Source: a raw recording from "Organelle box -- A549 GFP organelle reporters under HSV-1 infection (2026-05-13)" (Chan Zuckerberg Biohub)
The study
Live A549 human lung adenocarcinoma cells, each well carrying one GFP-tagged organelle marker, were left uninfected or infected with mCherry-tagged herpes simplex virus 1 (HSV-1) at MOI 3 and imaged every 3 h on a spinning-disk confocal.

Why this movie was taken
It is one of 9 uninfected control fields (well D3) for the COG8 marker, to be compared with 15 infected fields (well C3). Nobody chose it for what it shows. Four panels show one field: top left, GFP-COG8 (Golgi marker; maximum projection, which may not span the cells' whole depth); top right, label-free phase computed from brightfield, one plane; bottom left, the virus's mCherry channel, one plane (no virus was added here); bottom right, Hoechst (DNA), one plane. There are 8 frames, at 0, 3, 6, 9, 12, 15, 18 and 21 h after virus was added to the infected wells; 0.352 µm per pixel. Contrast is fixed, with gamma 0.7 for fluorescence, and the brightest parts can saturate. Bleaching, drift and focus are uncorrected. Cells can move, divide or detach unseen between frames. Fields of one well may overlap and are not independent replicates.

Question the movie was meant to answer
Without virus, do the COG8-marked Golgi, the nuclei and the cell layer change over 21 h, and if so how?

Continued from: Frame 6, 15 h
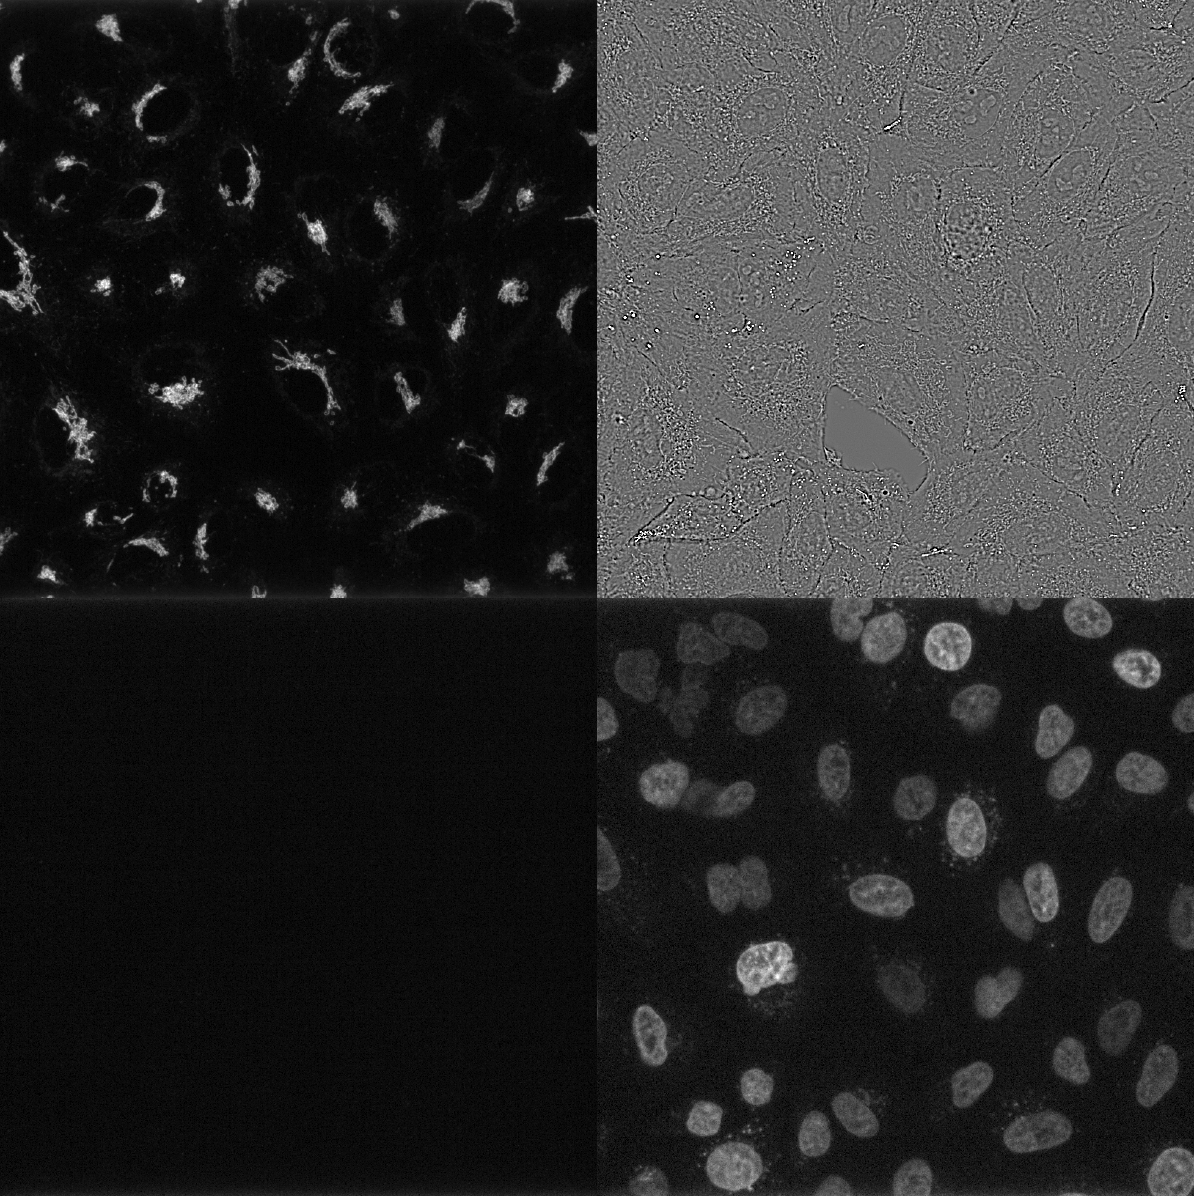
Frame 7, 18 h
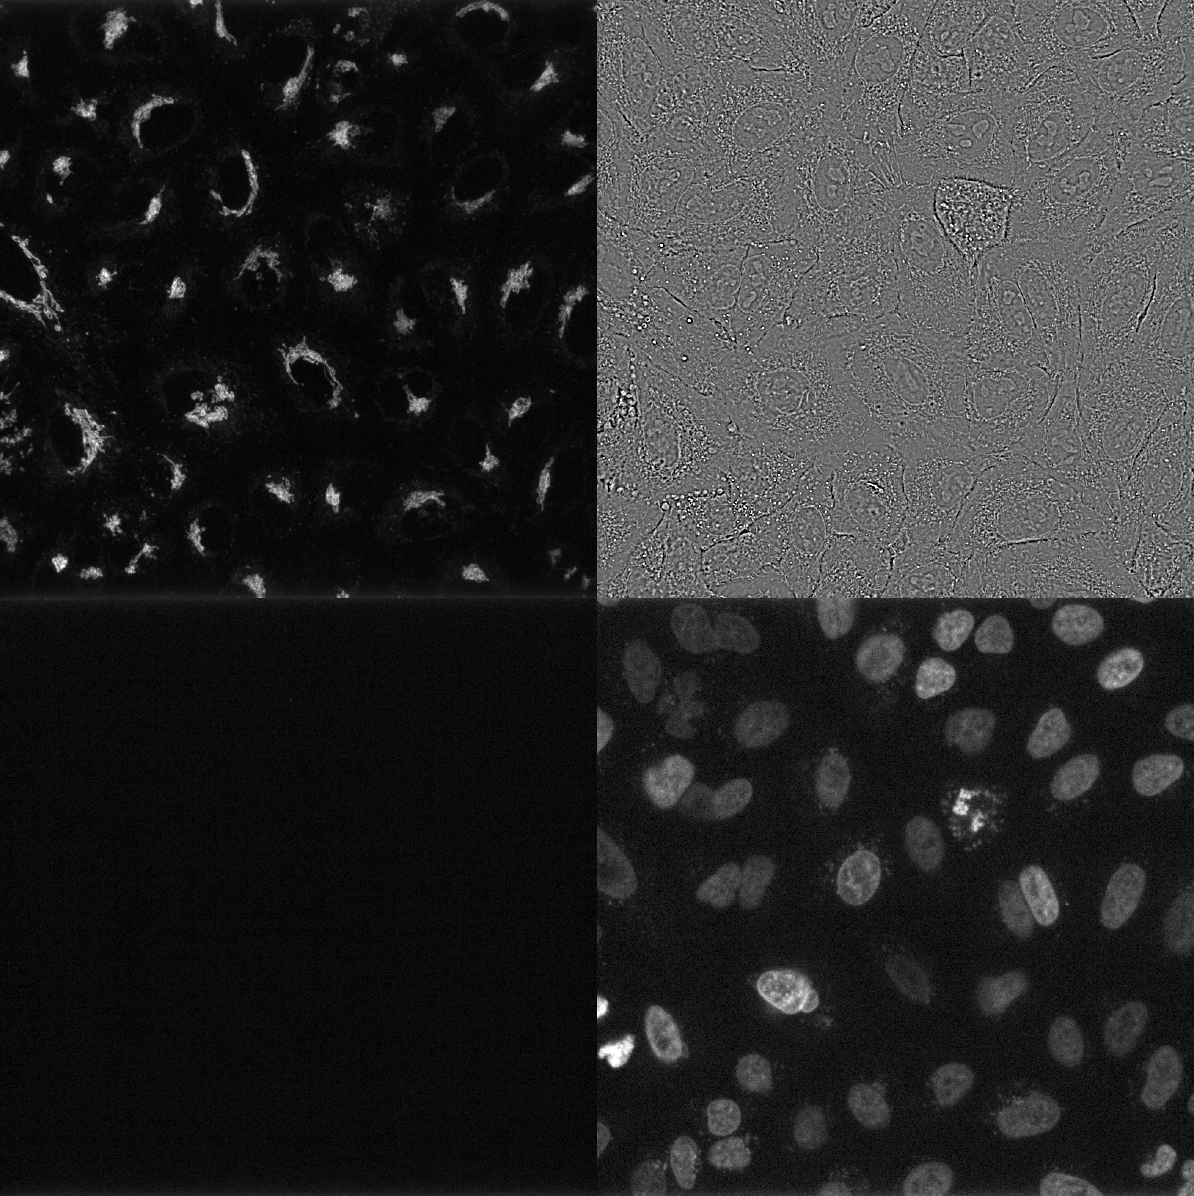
The open substrate is now fully covered, and the crowded layer is still dividing. Right of centre, one cell has probably entered mitosis: its intact oval nucleus has given way to bright, irregular chromatin clumps with no nuclear outline, its compact Golgi has dispersed into faint COG8 puncta, and the cell has drawn in to an angular, granular body. Its coarse vacuoles are not a new sign of dying, since they have lain over and beside the nucleus since 0 h. Hoechst-positive puncta were already in its cytoplasm at 12 and 15 h, so the specks around the clumps need not be broken chromatin. The clumps form no orderly plate, so an aberrant mitosis, or apoptosis, in which caspases can dismantle both Golgi and nucleus, remains possible.

Three large round nuclei, near the top, lower left and lower right corner, have probably divided unseen, leaving smaller pairs. The top pair's Golgi are still broken rings, suggesting recent exit, whereas the lower-left pair ringed at 15 h now has compact clumps. At the left edge, two intensely condensed chromatin masses amid scattered COG8 suggest late mitosis, or death.

The upper-left Golgi I thought might precede mitosis has largely regathered beside a single nucleus, so that split was reversible. The bright lobed nucleus persists, its Golgi looser; mCherry remains absent.

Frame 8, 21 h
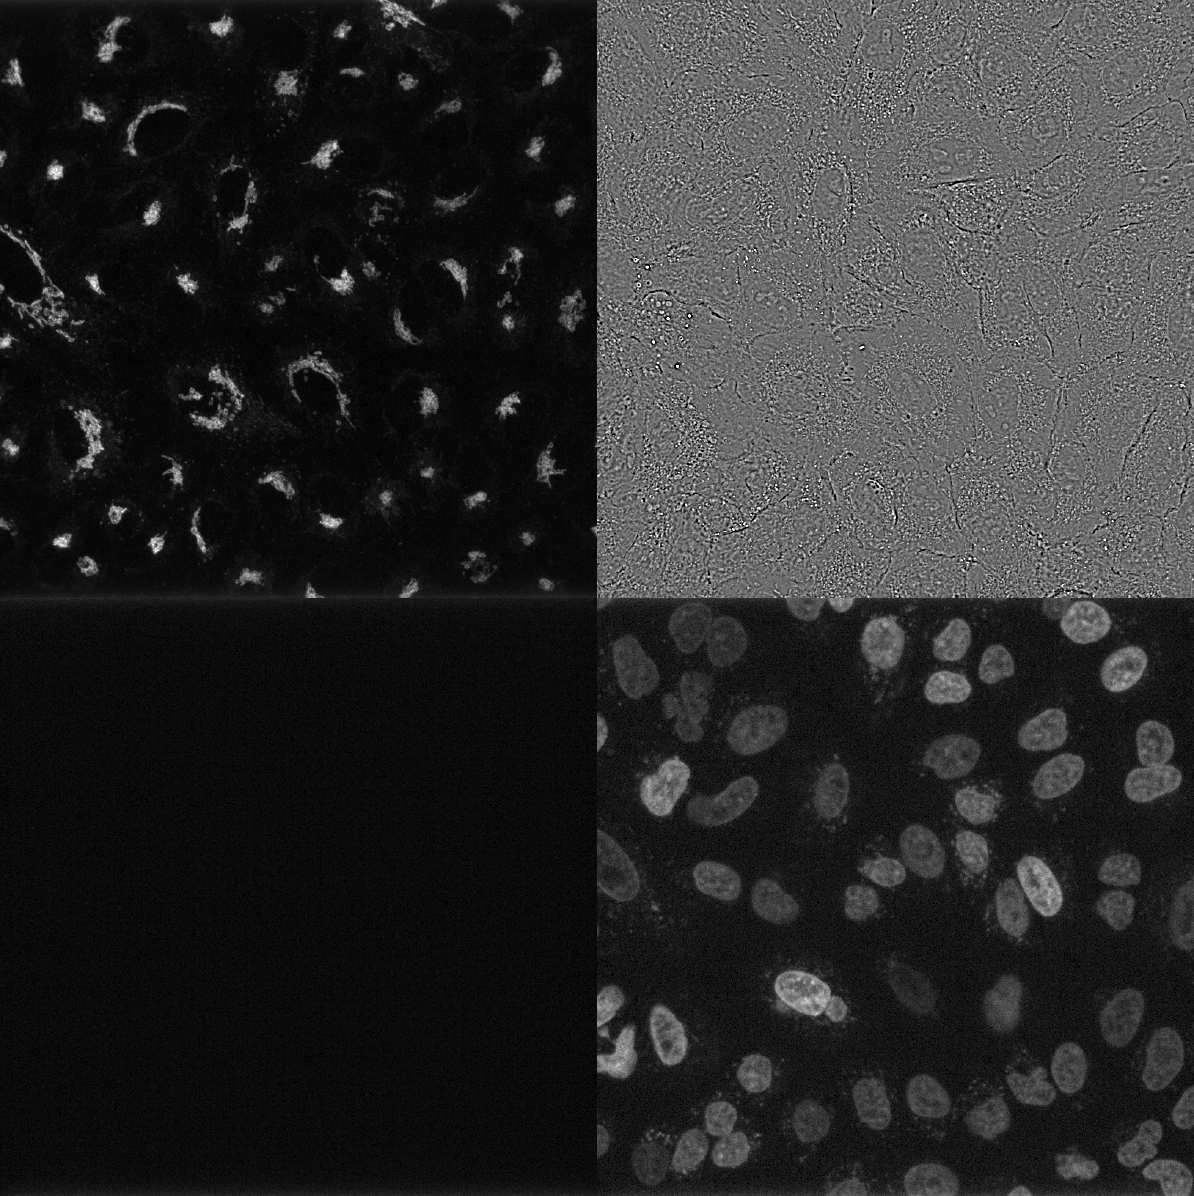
The vacuolated cell right of centre has probably divided: two smooth, decondensed nuclei now occupy its place, each surrounded by Hoechst-positive puncta as the parent's was, and the granular body has partly spread. This makes death unlikely for that cell. Its COG8 is still in broken curved pieces near the upper nucleus, consistent with recent exit. The left-edge condensed masses have also enlarged and dimmed, one now horseshoe-shaped, with a compact COG8 clump nearby; this favours mitosis over death.

Three more large nuclei, near the centre, at right and at lower right, have been replaced by smaller pairs, probably after unseen divisions. Their long Golgi arcs or clumps have become smaller COG8 clusters or strips near the daughters. At the bottom edge, a small lobed nucleus among broken COG8 pieces lies where a large one was, perhaps one daughter of another division whose partner is out of view. The bright lobed nucleus now carries a rounder, more separate small body, perhaps a nuclear bud or micronucleus.

Over 21 h, the uninfected layer thus closed its gaps while dividing; COG8 dispersed and regathered with mitosis and also remodelled in interphase. No clear death or mCherry signal marks this last interval.

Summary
In these uninfected A549 cells, the Golgi follows two schedules. In interphase, COG8 stays concentrated near the nucleus, probably gathered there by dynein and microtubules, while the ribbon changes shape. In mitosis, it breaks up and is shared between daughters. The clearest example is the cell near the top at 6 h, whose condensed chromosomes lay among COG8 blobs and puncta. By 9 h two interphase nuclei with drawn-out Golgi had replaced it. Daughters from the bottom edge had one compact clump each by 12 h.

Interphase Golgi also opened, ringed and regathered. The left-hand Golgi circled its nucleus from 6 to 12 h, coming further apart by 12 h, and two daughters with compact Golgi lay there at 15 h. Cells spread, migrated and divided until open substrate, about 27% of the field at 0 h and 1% at 15 h, was gone by 18 h. Nuclei in view rose from roughly 30 to 60, though migration and focus affect that count. A vacuolated cell with clumped chromatin and dispersed COG8 at 18 h was probably in mitosis rather than dying, judging by the paired nuclei at 21 h.

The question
Yes, all three change without virus. Golgi shape varies in interphase (left-hand ring at 6 and 12 h) and COG8 disperses in mitosis (6 and 18 h), but most cells keep COG8 on juxtanuclear Golgi at every time point. Large nuclei are repeatedly replaced by smaller pairs (compare 12 with 15 h), and open substrate at 0 h is fully covered by 18 h. No mCherry signal appears. Two other fields of this well behaved alike, closing their gaps and nearly doubling their nuclei.

The movie clearly shows that change occurs, but only partly how. Three-hour gaps hide most divisions and make lineages inferred, single-plane Hoechst is focus-dependent, and the projection may miss some Golgi. One field cannot give rates or show how infection differs.

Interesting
1. Hoechst-positive cytoplasmic puncta become more evident around several nuclei, from about 1 detected per nucleus at 6 h to about 3 at 15 and 21 h. They could be dye in lysosomes, mitochondrial nucleoids, cytosolic DNA or mycoplasma. Focus modulates the count, but nuclei are equally sharp at 6 and 21 h, so it is unlikely to explain the whole rise, and puncta also rose in two other fields of this well. I am fairly sure of the puncta, not their identity. Lysosome and mitochondrial markers, a dye-free control and mycoplasma PCR would distinguish these.

2. The bright, lobed nucleus shows no visible division while the field's nuclei roughly double, and by 21 h carries a separate small body. Its summed single-plane Hoechst signal is 3 to 4 times the median nucleus throughout, so the cell may be polyploid and arrested, with a bud or micronucleus. Its persistence is fairly certain, the cause is not. Calibrated DNA content, lamin and γH2AX staining, and EdU would test this.

3. Large nuclei often carry long Golgi arcs, whereas recent daughters have compact clumps. Golgi area rises with nuclear area (rank correlation about 0.5, repeated cells not independent), and Golgi span is about 20 µm at the largest nuclei against 14 to 15 µm at smaller ones. Golgi extent may grow through the cell cycle, or follow cell spreading. My confidence is moderate, since exceptions occur. A FUCCI reporter with frequent z-stacks, measuring Golgi length against cell-cycle phase and cell area, would separate these.

